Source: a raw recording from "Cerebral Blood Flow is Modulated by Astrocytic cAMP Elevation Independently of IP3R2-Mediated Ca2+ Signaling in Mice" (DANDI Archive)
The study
The authors ask whether a rise in astrocyte cAMP changes the diameter of brain blood vessels in mice, and whether this needs calcium release through IP3R2. bPAC, a bacterial enzyme that makes cAMP under blue light, was expressed in cortical astrocytes by AAV.

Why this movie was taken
It is one of several recordings of astrocyte cAMP and calcium in bPAC mice, not chosen for what it shows, so it may be uneventful. Male C57BL/6j mouse, 11 weeks, somatosensory cortex; two-photon, one field, two channels. Left: Pink Flamindo, brighter when cAMP rises. Right: GCaMP, brighter when calcium rises. Clock 0 to 149, but each 'second' is one stored frame; the true interval is unknown. The light time is not stored; both channels go dark at 36 to 38, probably from detector shielding during the pulse. Stored frames 1-150 of 200, smoothed, fixed contrast set separately for each panel; motion and bleaching uncorrected. Flickering grain and fine ripples are detector noise. Scale and whether the mouse was awake are not recorded.

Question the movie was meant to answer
Do the astrocyte cAMP and calcium signals differ before and after the blue-light pulse, and if so where and when?

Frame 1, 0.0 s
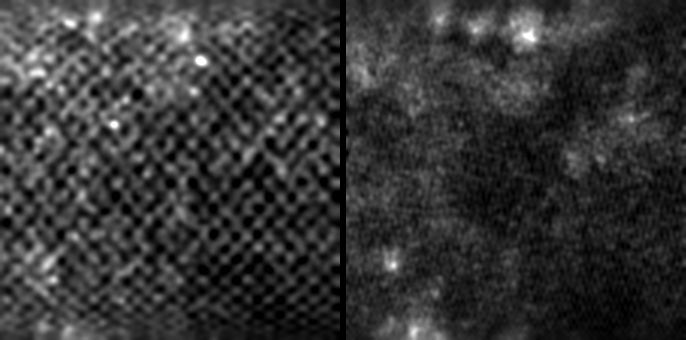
Astrocytes in mouse somatosensory cortex fill the space between neurons and vessels with fine, sponge-like processes and wrap the vessels with endfeet. Their cAMP normally rises when Gs-coupled receptors, such as those for noradrenaline, activate adenylyl cyclase, and it then acts through PKA and Epac. Much of their calcium signalling, especially in the soma and large branches, comes from ER stores through IP3R2. The two pathways can influence each other and might both act on vessel tone. bPAC bypasses the receptors: blue light makes the astrocytes synthesise cAMP directly, so the experiment asks whether calcium follows.

No pulse is evident yet, so this is the presumed baseline. In the GCaMP panel, a few compact bright sites, clustered along the upper edge and at the lower left, stand out from a faint, uneven haze. They are probably somata, thick branches or endfeet, with the haze coming from fine processes. One frame cannot separate high calcium from dense expression. Pink Flamindo gives only weak signal, somewhat stronger toward the upper left, and no cell can be outlined because the lattice across it is detector noise. That fits low resting cAMP, but weak expression would look the same. No vessel can be identified with confidence.

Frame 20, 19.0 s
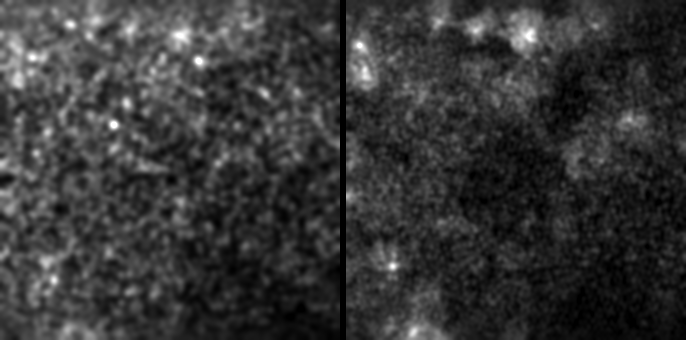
One astrocyte compartment near the left border, below the top corner, raises its calcium before any evident blue-light pulse. GCaMP there is only diffuse through frame 16; its lower part brightens at frame 18, and by frame 19 two bright spots joined by a fainter rim stand out, with the compartment about 50% above its usual level. The rise is local and completed within about three stored frames, while most of the field stays unchanged. This is probably a spontaneous event, perhaps ER release through IP3R2, though calcium entry or local input could also cause it. The tissue shifts slightly sideways at frame 18 but is nearly back at frame 19, when the event is strongest, so movement alone does not explain it. The rim could be an endfoot around a small vessel or a soma around its nucleus.

The earlier bright GCaMP sites hold nearly steady, suggesting dense expression or high resting calcium rather than brief transients. Several coincide with fixed Pink Flamindo spots, so both channels probably see the same structures, through co-expression, autofluorescence or bleed-through. Pink Flamindo shows no field-wide cAMP rise, but it does brighten over the calcium event, by about a sixth of the GCaMP gain. That is probably GCaMP light leaking into the Pink Flamindo channel, although a small local cAMP rise cannot be excluded. Calcium here is therefore already active at baseline.

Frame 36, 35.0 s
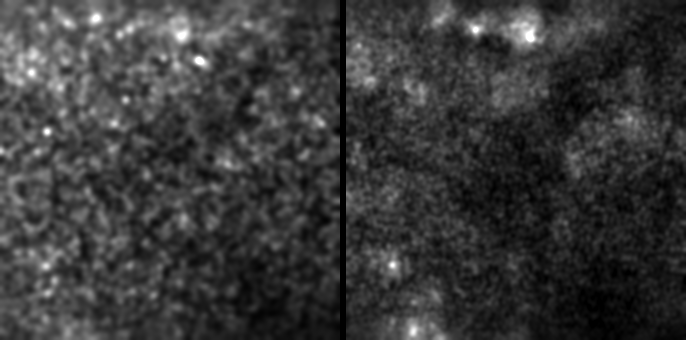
The astrocyte compartment near the left border quickly ends its calcium rise. It is still about 30% above its usual GCaMP level at frames 20 and 21, mainly in the lower spot, and by frame 22 the spots and rim have faded into a diffuse patch. Rise and fall each took about three stored frames, so this was a brief, self-limited event that did not visibly spread to its neighbours. SERCA pumps returning calcium to the ER, with export across the membrane, probably ended it. Pink Flamindo over the same compartment falls back with it, at the same small fraction of the GCaMP change, which fits leakage of GCaMP light better than a separate cAMP signal.

GCaMP then climbs slightly across the field in the last three frames, from its steady level to about 10% above it at frame 35. That is larger than any earlier field-wide fluctuation and may be a weak, widespread calcium rise before the dark interval, although the tissue also shifts slightly at frame 34.

Pink Flamindo drifts upward too, most at frames 34 and 35, but by a similar amount in bright and dim tissue. Such an even gain looks more like detector offset than cAMP. Its small spots brighten and dim at fixed places without a trend, more like granules than cAMP signalling. Frame 35 is therefore not a flat reference; the steadier frames before 33 are better.

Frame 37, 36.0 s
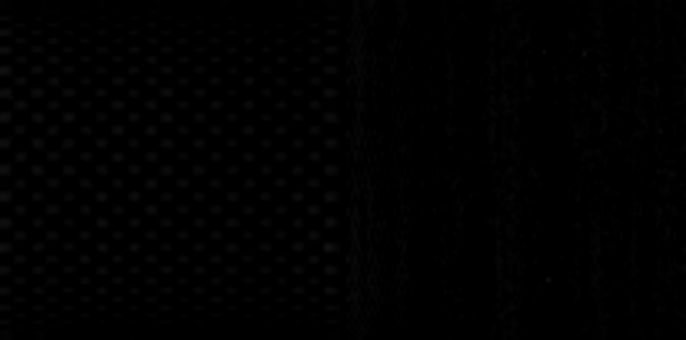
The astrocytes are probably receiving the blue-light pulse now, but their response is hidden. Both Pink Flamindo and GCaMP vanish within one stored frame, including the GCaMP sites that held steady throughout baseline. No fall in cAMP or calcium would erase every structure at once, so this is lost detection, probably shielding; the faint lattice and stripes left behind match no cell and are detector pattern.

If this is the pulse, bPAC's flavin-binding domain should be absorbing blue light and switching on its cyclase, which makes cAMP from ATP. In other work the activity of bPAC declines with a time constant of about 10 s after a half-second flash (PMC8522238), so cAMP could keep building once imaging returns, though phosphodiesterases would oppose it.

The gap will hide the onset of any response. The baseline calcium event rose within about three frames, so much of a similar rise could fall inside even a short gap. The fair test is whether later signals exceed the spread of the whole steady baseline, since GCaMP and Pink Flamindo were both already drifting up by frame 35, and whether a Pink Flamindo gain is larger than leaked GCaMP light would give.

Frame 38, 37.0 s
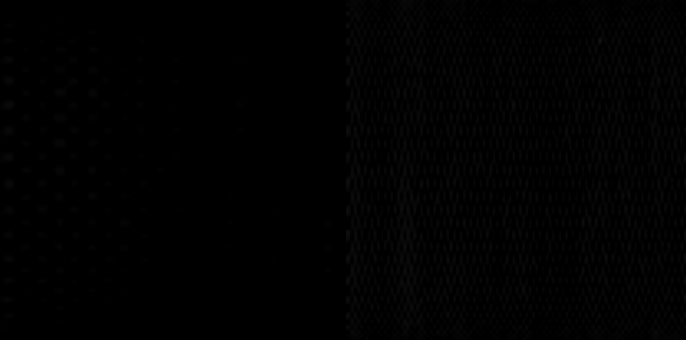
The astrocytes' cAMP and calcium remain unreadable for a second stored frame. Neither Pink Flamindo nor GCaMP shows a soma, process or endfoot, even where GCaMP sites were steadily bright before the gap. The faint residual pattern weakens in the Pink Flamindo panel and becomes a finer, regular mesh in the GCaMP panel. It follows no astrocyte shape, so this is changing detector interference, not cAMP falling or calcium rising.

If blue light is reaching the tissue, bPAC is probably making cAMP throughout the expressing astrocytes now, with PKA and Epac engaged as it builds. Any calcium response would come later in that chain, for example if PKA made IP3 receptors release calcium more readily, as reported in other cells. Nothing here tests this. The order of cAMP and calcium onset may be lost if both begin before detection returns.

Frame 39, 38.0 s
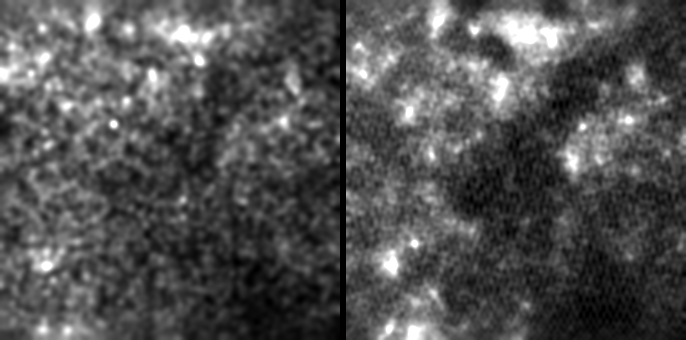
The astrocytes' calcium is now strongly raised across the field. When detection returns at frame 38, GCaMP averages about 2.3 times its baseline level above the display floor, and roughly nine tenths of the tissue exceeds its earlier range. The upper-edge, left-border and lower-left sites brighten, and compact sites that were only faint haze before the gap, such as those right of the dark band and just inward of the lower-left sites, are now three to five times brighter. The gain differs from place to place and is smallest in absolute terms in the dark band and the dimmest corner, so it is not an even detector offset. A change of depth would not double nearly all of the tissue, and the steadiest Pink Flamindo points keep their places and brightness. ER release through IP3R2 could produce such a surge, whether set off by bPAC-made cAMP, noradrenaline released if the flash startled the animal, or light acting on tissue directly. The onset lies in the gap, frames 36 and 37.

Pink Flamindo is about 30% brighter too, but its new signal has nearly the same map as the GCaMP gain, at about one seventh of its size, as in the baseline event. It is probably mostly leaked GCaMP light, so a cAMP rise cannot yet be read.

The dark band from the upper right to the centre could be a vessel or tissue with little expression; its walls are not resolved, so diameter cannot be judged.

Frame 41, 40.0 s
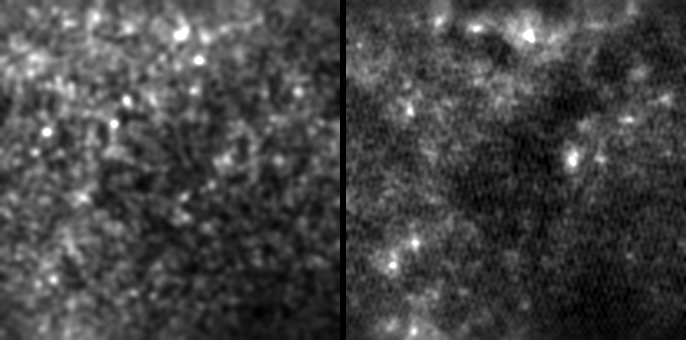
The astrocytes now begin to clear their calcium. GCaMP stays near its peak at frame 39 and then drops sharply, losing more than half of its excess by frame 40. SERCA and export across the membrane probably drive this. The sites are not in step: the left-border compartment and the lowest site are already falling at frame 39 and near baseline at frame 40, whereas the compact site right of the dark band and the one just inward of the lower-left sites still brighten at frame 39 and remain high at frame 40. Calcium that is still rising in some places while falling in others is hard to explain as an after-effect of the flash on the detector.

One patch below the upper edge narrows to an oblique streak, then becomes diffuse. It could be a branch holding calcium slightly longer, or a small depth change; the tissue also sits slightly sideways at frames 38 and 39, but this does not account for the overall rise.

Pink Flamindo falls much less than GCaMP. At frames 38 and 39 its gain is close to what leaked GCaMP light predicts, but at frame 40 about half of it remains unexplained, and this remainder is larger where Pink Flamindo was already brighter. That could be the first sign of cAMP building up as calcium falls, though a change in the sensor caused by the blue light is also possible.

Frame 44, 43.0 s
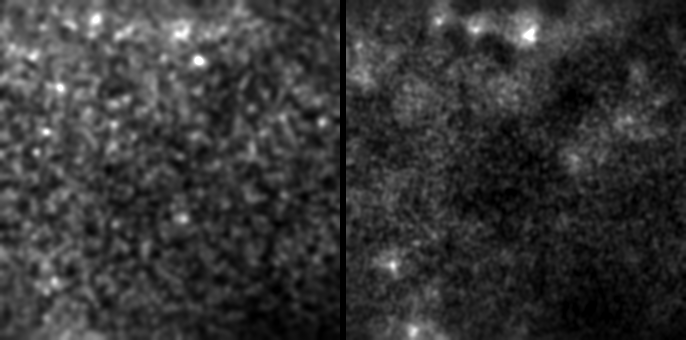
The astrocytes nearly finish clearing their calcium, so the field-wide rise lasted only about five stored frames after detection returned. Field-average GCaMP is back near baseline by frame 43. The slowest sites go last: the compact site right of the dark band drops to a faint, diffuse patch between frames 40 and 41, a point below the upper left corner fades in the same step, and the one just inward of the lower-left sites is lost by frame 42. The dense upper-edge and lower-left sites stay bright because they were bright before the pulse. Such staggered endings fit compartments in which SERCA and export clear calcium at different rates, or release that ended later; endfeet, branches and somata could differ in this way, but their identity is not resolved.

Pink Flamindo declines more slowly. Once GCaMP is near baseline, leaked light can account for little of the Pink Flamindo signal, yet its diffuse glow still exceeds baseline by about 7% in the brighter tissue, while its fixed spots mostly persist unchanged. This small, indicator-shaped gain fits a weak cAMP rise outlasting the calcium signal, as expected if bPAC remains active for seconds after light. In other work, related mApple-based calcium sensors photoswitch under blue light (PMC4846379), so a direct effect on Pink Flamindo remains an alternative.

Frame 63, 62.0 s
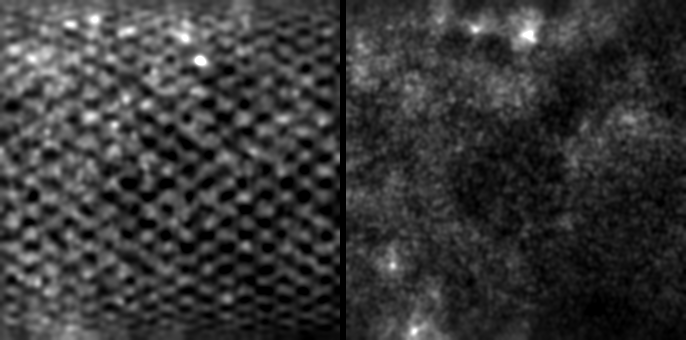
The astrocytes settle into low, nearly steady calcium, while a small Pink Flamindo gain fades more slowly. GCaMP is only slightly above baseline at frames 44 to 51 and then flat, and the compact site right of the dark band stays a faint patch bordering it. No second, delayed calcium rise emerges. The leftmost upper-edge site softens into haze by frame 62 and the upper of the lower-left pair looks weaker, while their brightest neighbours persist. That could be further calcium clearance, but slow focus drift or bleaching would look similar.

The diffuse Pink Flamindo signal remains about 5 to 7% above baseline in the brighter tissue at frames 44 to 51, is about 2% above at frames 52 to 55, and is indistinguishable from baseline by frames 56 to 62. This could be a weak cAMP rise ending as bPAC switches off and phosphodiesterases degrade its product. It is too small to see in single frames, and a direct effect of blue light on the sensor is not excluded. An additional even brightening across bright and dim tissue is probably detector offset, and the coarse lattice at frames 46 and 62 is interference.

One point in the upper-left tissue brightens by frame 49 and weakens by frame 62, and two nearby points further left partly alternate. cAMP diffuses readily through cytoplasm, so isolated points are more probably fluorescent granules crossing an unsteady focal plane.

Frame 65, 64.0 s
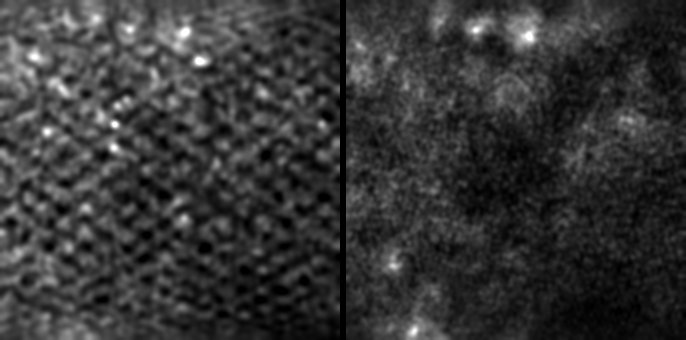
The astrocytes probably have not signalled here; a slightly different depth of the same cells seems to have come into focus. Between frames 63 and 64 the diffuse GCaMP patch below the upper-edge sites resolves into a faint ring with a dimmer centre, while the leftmost upper-edge site regains definition and its neighbour broadens. The ring could be a soma's cytoplasm around a sensor-poor nucleus, or an endfoot around a small vessel. A local calcium rise could also reveal such a rim, but the haze does not brighten generally.

In the same step, several Pink Flamindo points sharpen in the upper-left tissue. Isolated points are hard to explain as cAMP, which diffuses through cytoplasm, so simultaneous change in both channels favours a depth shift revealing granules. The weaker lattice also makes small points easier to see.

The return of the leftmost site weakens my suggestion that its softening was calcium clearance. No sustained cAMP or calcium rise is evident.

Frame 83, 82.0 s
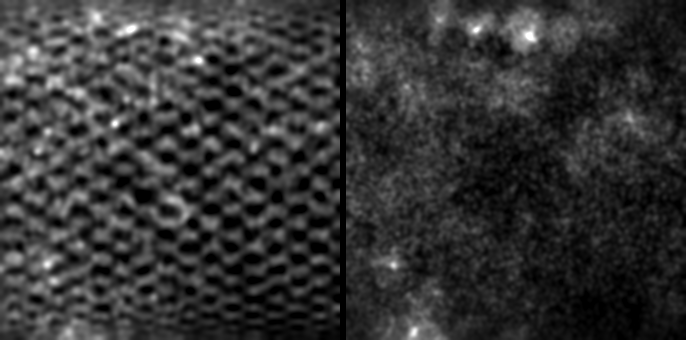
The left-border astrocyte compartment, which was active before the pulse, probably raises its calcium again, weakly and briefly. Its GCaMP goes about 20% above its usual level at frames 77 and 78, shows two spots much like those of the baseline event, and is back by frame 81. The brightest upper-edge site also peaks at frame 79. The tissue shifts sideways at frames 76 and 77, and several Pink Flamindo points dim briefly then, so movement or a depth change may contribute; but the compartment stays raised at frames 78 to 80, after most of the shift is gone. A repeat at a site already active at baseline does not point to bPAC, and ER release through IP3R2 is only one possible source.

Elsewhere calcium stays near its low level. The GCaMP ring below the upper-edge sites has merged into a diffuse patch by frame 67 and stays that way. Such a brief appearance fits a passing focal plane, although a short calcium change in a soma or endfoot remains possible. The upper of the lower-left pair dims around frames 70 to 73, then is compact and bright again by frame 79, so its earlier dimming was not lasting calcium clearance.

Pink Flamindo shows no renewed cAMP rise. One point in the upper-left tissue keeps its place while its neighbours come and go, as expected of granules. The stronger texture at frame 82, including a small loop near the centre, is probably detector interference.

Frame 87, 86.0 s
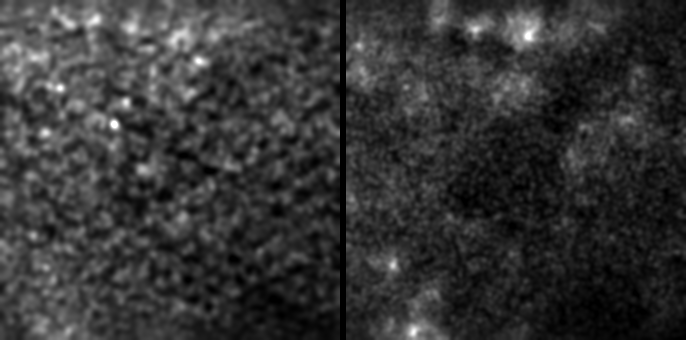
The astrocytes show no new cAMP or calcium response; both signals remain near the level they settled at after the presumed pulse. GCaMP stays brightest at the same upper-edge and lower-left sites. The upper of the lower-left pair softens at frame 83 and is compact again at frame 84, too brief to separate a small calcium fluctuation from a focus shift.

In Pink Flamindo, one point in the upper-left tissue holds its position and brightens modestly as the lattice fades. To its left, a point is bright at frame 83, missing at 84, bright at 85 and weaker at 86, while another spot appears above it at frames 84 and 86. Such switching, without a change in the surrounding cytoplasm, fits granules at slightly different depths better than cAMP, which would spread and be cleared more smoothly. The small central loop disappears with the lattice, supporting interference rather than a cell. A weak, diffuse cAMP rise remains possible below this noise.

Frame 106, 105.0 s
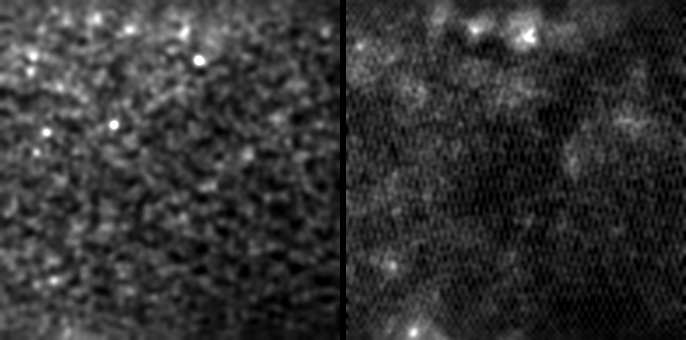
The astrocytes still show no field-wide cAMP or calcium response; what changes is a few Pink Flamindo points. The previously steady point in the upper-left tissue nearly vanishes at frame 96 and is bright again by frame 99, while two points to its left vary on their own. Another, below the upper edge, strengthens by frame 96 and stays bright through frame 105 without a matching GCaMP spot. The surrounding cytoplasm does not brighten with any of them, arguing against spreading cAMP. They are probably granules crossing the focal plane, such as lipofuscin or sensor trapped in lysosomes, as reported for other mApple-based red sensors.

GCaMP remains bright at the upper-edge and lower-left sites. The upper of the lower-left pair is dimmer by frame 105, and haze bordering the dark band looks like a thin rim, perhaps a process or endfoot. Both changes are within earlier fluctuations, and detector stripes at frames 102 and 105 sharpen apparent texture, so renewed calcium signalling is not established.

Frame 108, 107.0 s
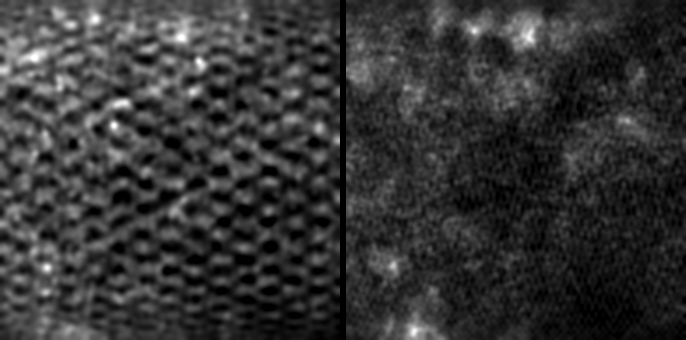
The astrocytes show no convincing cAMP or calcium response here; a small shift in depth probably explains most of the change. In Pink Flamindo, the point below the upper edge and one near the left border are still bright at frame 106, but by frame 107 the first is much weaker and the second is lost, while the point between them persists, dimmer. The surrounding cytoplasm neither brightens nor dims with them, which fits granules better than cAMP. Strong detector interference at frame 107 could also hide them, and it makes the straight oblique line there unsafe to read as a process or vessel.

GCaMP at the upper-edge and lower-left sites stays near its earlier level. The thin rim beside the dark band is already diffuse at frame 106, weakening my suggestion of a process or endfoot. A small, faint ring below the upper-edge sites at frame 107 could be a soma around its nucleus or an endfoot, but one frame cannot establish either, or a calcium rise.

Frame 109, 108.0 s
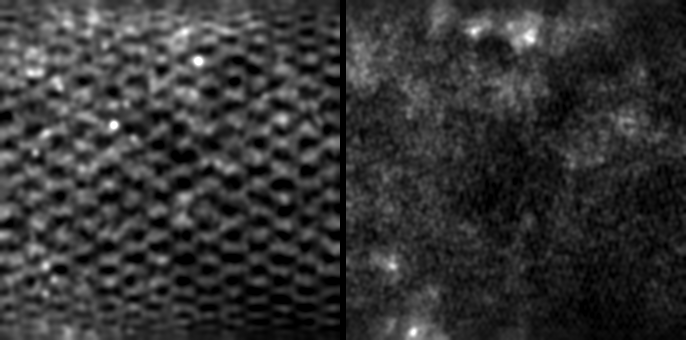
The astrocytes show no new cAMP or calcium response; the same fixed structures probably came back into view as the focal depth shifted slightly. In Pink Flamindo, the point below the upper edge is bright again one frame after it weakened, at nearly the same place, and the steady point in the upper-left tissue brightens with it. A point at the lower left dims instead, while the GCaMP site it coincides with hardly changes. Such opposite changes, with no brightening of the surrounding cytoplasm, fit granules at different depths better than a shared rise in cAMP. The detector lattice is still strong, so it alone is unlikely to have hidden the point at frame 107.

The oblique line is gone, which supports interference rather than a process or vessel. The faint GCaMP ring has also merged into haze, so it gives no evidence of a soma, endfoot or calcium event. Slightly brighter GCaMP haze along the left border is within earlier flicker.

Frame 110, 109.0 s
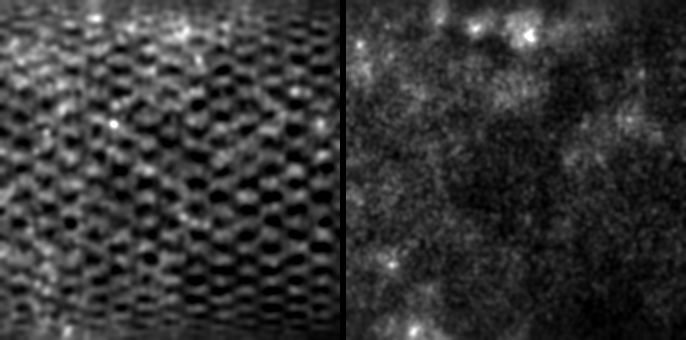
The astrocyte compartment near the left border, which had the baseline calcium event, may be starting another rise. Within one stored frame, its diffuse GCaMP patch gives way to a compact bright spot with a weaker one below it, much like the two spots at frame 19. I called the brighter haze there at frame 108 flicker; it may instead have been the start of this change. Local ER release through IP3R2 or calcium entry could cause it, and a repeat at a site already active before the pulse would not point to bPAC. A depth shift is equally plausible, because the leftmost upper-edge site also narrows in this step. Other GCaMP sites hold steady, so any rise is local.

Pink Flamindo shows no matching cAMP rise. The point below the upper edge fades again while the one in the upper-left tissue persists, as expected of granules. Changes elsewhere in that panel follow the shifting detector lattice.

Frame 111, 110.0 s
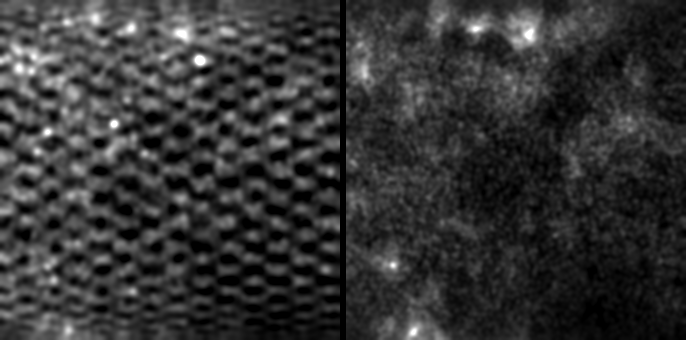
The left-border astrocyte compartment does not build on its possible calcium rise. Its compact upper GCaMP spot is gone after one frame, while the weaker spot below it brightens and lengthens; the compartment as a whole is only about 12% above its usual level. A calcium signal moving along a branch could do this, but the leftmost upper-edge site broadens again and the upper of the lower-left pair sharpens in the same step. A depth shift through several structures is therefore at least as likely, which weakens my suggestion of a further event.

Pink Flamindo brightens in a small cluster at about the place of that lower GCaMP spot. A match of this kind does not separate the possibilities: GCaMP light leaking into the Pink Flamindo channel would copy a calcium rise, and one structure coming into focus would brighten both. It is no evidence for local cAMP, and the strong lattice adds to it. The point below the upper edge returns strongly, and two others appear left of the steady point in the upper-left tissue, without a general brightening of cytoplasm. They again behave like granules.

The thin GCaMP rim beside the dark band is faintly visible again, so a real process or endfoot moving in and out of focus remains possible.

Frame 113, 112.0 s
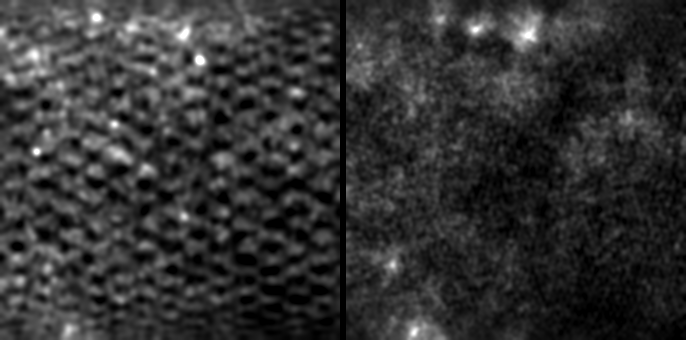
The left-border astrocyte compartment is back to its usual diffuse GCaMP patch by frame 111 and stays so at frame 112, so its possible calcium rise lasted only about two frames and did not spread. The Pink Flamindo cluster at the same place breaks up in the same step. This shared loss does not require cAMP to have changed: either one structure left focus, or a very brief calcium rise ended and took with it the GCaMP light that leaks into the Pink Flamindo channel.

Pink Flamindo points again behave independently: left of the steady point in the upper-left tissue, one is bright through frame 111 and gone at frame 112, when another just below it, faint at frame 110, becomes bright. That is more likely two granules at different depths than one moving or cAMP spreading. The blurred patches below them follow the changing lattice.

The GCaMP rim beside the dark band shows as a short streak at frame 111, then blurs, so a process or endfoot remains only possible. No sustained response appears.

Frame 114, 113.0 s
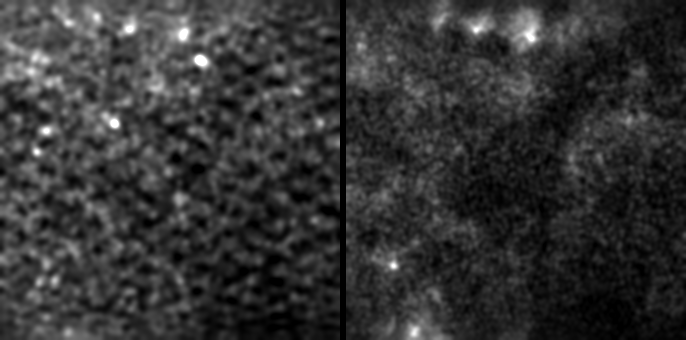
The astrocytes show no new cAMP or calcium response, but this step helps settle what the Pink Flamindo points are. Left of the steady point in the upper-left tissue, the spot lost at frame 112 is back at its old place while the one just below it stays bright. Seeing both at once supports two separate granules rather than one moving object or spreading cAMP.

The steady point and the one below the upper edge also brighten, and another near the upper edge becomes compact, while its neighbour further left dims. The cytoplasm between them does not brighten, so a depth shift remains likelier than cAMP synthesis. The weaker lattice also makes points clearer, and the blurred patches below the steady point vanish with it, confirming they were interference.

In GCaMP, the upper of the lower-left pair becomes more compact and the largest upper-edge site broadens slightly, both within earlier flicker. The left-border compartment stays diffuse, with no renewed calcium event.

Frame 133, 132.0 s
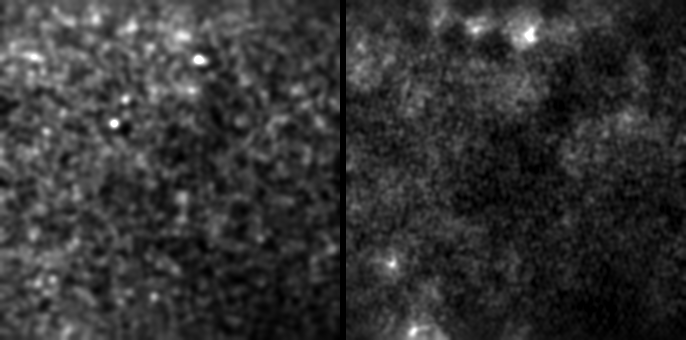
The left-border astrocyte compartment probably raises its calcium weakly once more. Its GCaMP is about 13 to 24% above its usual level from frames 119 to 123, then settles by frame 124, and the leftmost upper-edge site brightens briefly at frames 122 and 123. The gain exceeds flicker and lasts longer than a single-frame focus change, but sideways tissue movement at frame 119 leaves a motion contribution possible. The compartment was already active before the pulse, so this looks like ongoing spontaneous signalling rather than a lasting bPAC effect. The rest of the field stays low.

Pink Flamindo shows no sustained cAMP rise. The clearest sign of what its points are comes at frame 125, when the steady point, the one below the upper edge and the two to the left almost vanish together, while the tissue shifts sideways and GCaMP structures blur slightly. Most are back at their old places at frame 126. Such a shared, one-frame loss with no fall in the surrounding cytoplasm fits a depth shift across granules, not cAMP leaving and returning. A small sideways displacement persists to about frame 128.

The spot just above the steady point at frames 131 and 132 was also visible at several earlier times, such as frames 17 to 21 and 51, so it too is probably a fixed granule. The upper of the lower-left pair shows no lasting change.

